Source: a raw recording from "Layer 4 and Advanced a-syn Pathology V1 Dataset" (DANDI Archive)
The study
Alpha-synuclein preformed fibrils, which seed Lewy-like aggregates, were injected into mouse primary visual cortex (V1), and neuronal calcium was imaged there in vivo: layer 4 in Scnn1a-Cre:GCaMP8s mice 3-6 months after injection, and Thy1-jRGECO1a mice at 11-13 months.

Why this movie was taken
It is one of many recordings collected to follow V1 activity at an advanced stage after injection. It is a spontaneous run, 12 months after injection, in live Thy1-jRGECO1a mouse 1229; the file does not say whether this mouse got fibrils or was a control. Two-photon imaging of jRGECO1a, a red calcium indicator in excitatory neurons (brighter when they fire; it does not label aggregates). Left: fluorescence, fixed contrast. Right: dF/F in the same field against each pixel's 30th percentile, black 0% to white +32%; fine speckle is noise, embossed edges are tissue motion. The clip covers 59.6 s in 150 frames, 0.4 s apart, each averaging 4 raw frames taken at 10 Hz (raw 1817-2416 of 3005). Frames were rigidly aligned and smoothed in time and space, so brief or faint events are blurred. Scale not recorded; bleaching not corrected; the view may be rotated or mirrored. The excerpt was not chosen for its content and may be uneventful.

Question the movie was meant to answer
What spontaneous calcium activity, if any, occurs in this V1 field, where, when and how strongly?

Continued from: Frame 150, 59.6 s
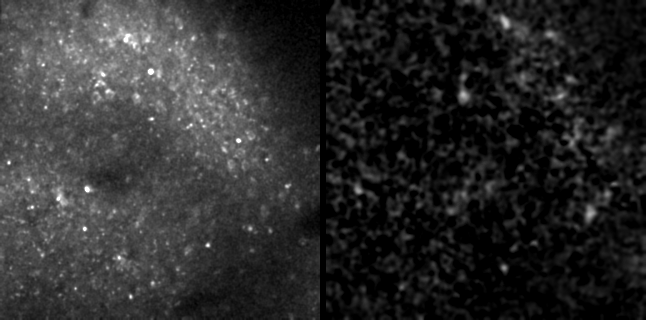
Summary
Excitatory neurons in this V1 field fire sparsely and in turn, on a background of neuropil activity that rises and falls together. Spikes admit calcium through voltage-gated channels, jRGECO1a brightens, and pumps and buffers then clear the calcium. Without a visual stimulus, recurrent, thalamic and arousal-related input probably drive this firing, though none was measured.

The field opens mostly quiet (0.0 s). A site near the field edge is active from 0.8 to 9.6 s, with a neighbour at 2.8-6.4 s. An inner-edge neuron of the bright band bursts at 18.0 s, and the same position is active again at 32.8-33.6 and 58.8-59.2 s. A dimmer-tissue site fires intermittently, notably at 18.0, 24.8-25.6, 32.0-34.4, 36.0-40.0 and 46.8-47.2 s. After a deep lull around 19-20 s, the field is busiest around 32-41 s, partly during tissue movement, falls to a lull by 44.0 s, then resumes. One band neuron bursts at 33.2, 41.2, 49.2-49.6, 52.0 and 56.8 s.

The diffuse signal swings across the field from about 9% below to 7% above its median. Bright puncta do not follow these swings, as a brightness change would require, and sharpness is lost mainly at about 32.4-36 s. Most swings are therefore probably shared neuropil calcium.

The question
The movie answers this partly. Spontaneous activity is present on two scales. Compact sites are local, staggered and recurrent, in the bright band and the dimmer tissue, with no moment when most fire together. The neuropil probably fluctuates synchronously across the field, and more local sites tend to be active when it is high. The best local evidence is a signal that opposes its background or also brightens in raw fluorescence: 25.6 s, 36.8 s, 49.2-49.6 s and 58.8-59.2 s. The strongest signals exceed the +32% display ceiling; in raw fluorescence they reach roughly 50-85% above their own baseline. Most are weaker.

Spike counts, exact durations and a reliable count of active cells remain unresolved, because of smoothing, tissue movement and few outlined somata. With unknown treatment and no comparison, the movie says nothing about whether alpha-synuclein pathology altered activity.

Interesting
1. One dimmer-tissue site bursts repeatedly at the same position, from 15.6 to 56.8 s. It could be an intrinsically bursty neuron or one receiving recurrent drive. I am fairly confident of the recurrence, not of its cause. Faster imaging of the full run, with pupil and locomotion recorded, then targeted patch recording, would test this.

2. Three touching band sites fire in changing combinations: two together at 32.8, 41.2 and 56.8 s, one of these alone at 12.4 s and the other alone at 49.2 s, and a different pairing at 50.8-52.8 s. Neighbours sharing some input are likelier than compartments of one neuron. Higher-resolution volumes with sparse labelling and motion-corrected pairwise correlations would confirm this.

3. Very bright puncta persist throughout with little consistent dF/F, even while the neuropil around them swings. They could be lysosomal indicator, known from Thy1-jRGECO1a mice [PMC6181368], or age-related lipofuscin; their link to pathology is unknown. I am confident they persist, not what they are. Spectral or lifetime imaging, unlabelled age-matched mice, and LAMP1 and phospho-synuclein staining of the same tissue would identify them.

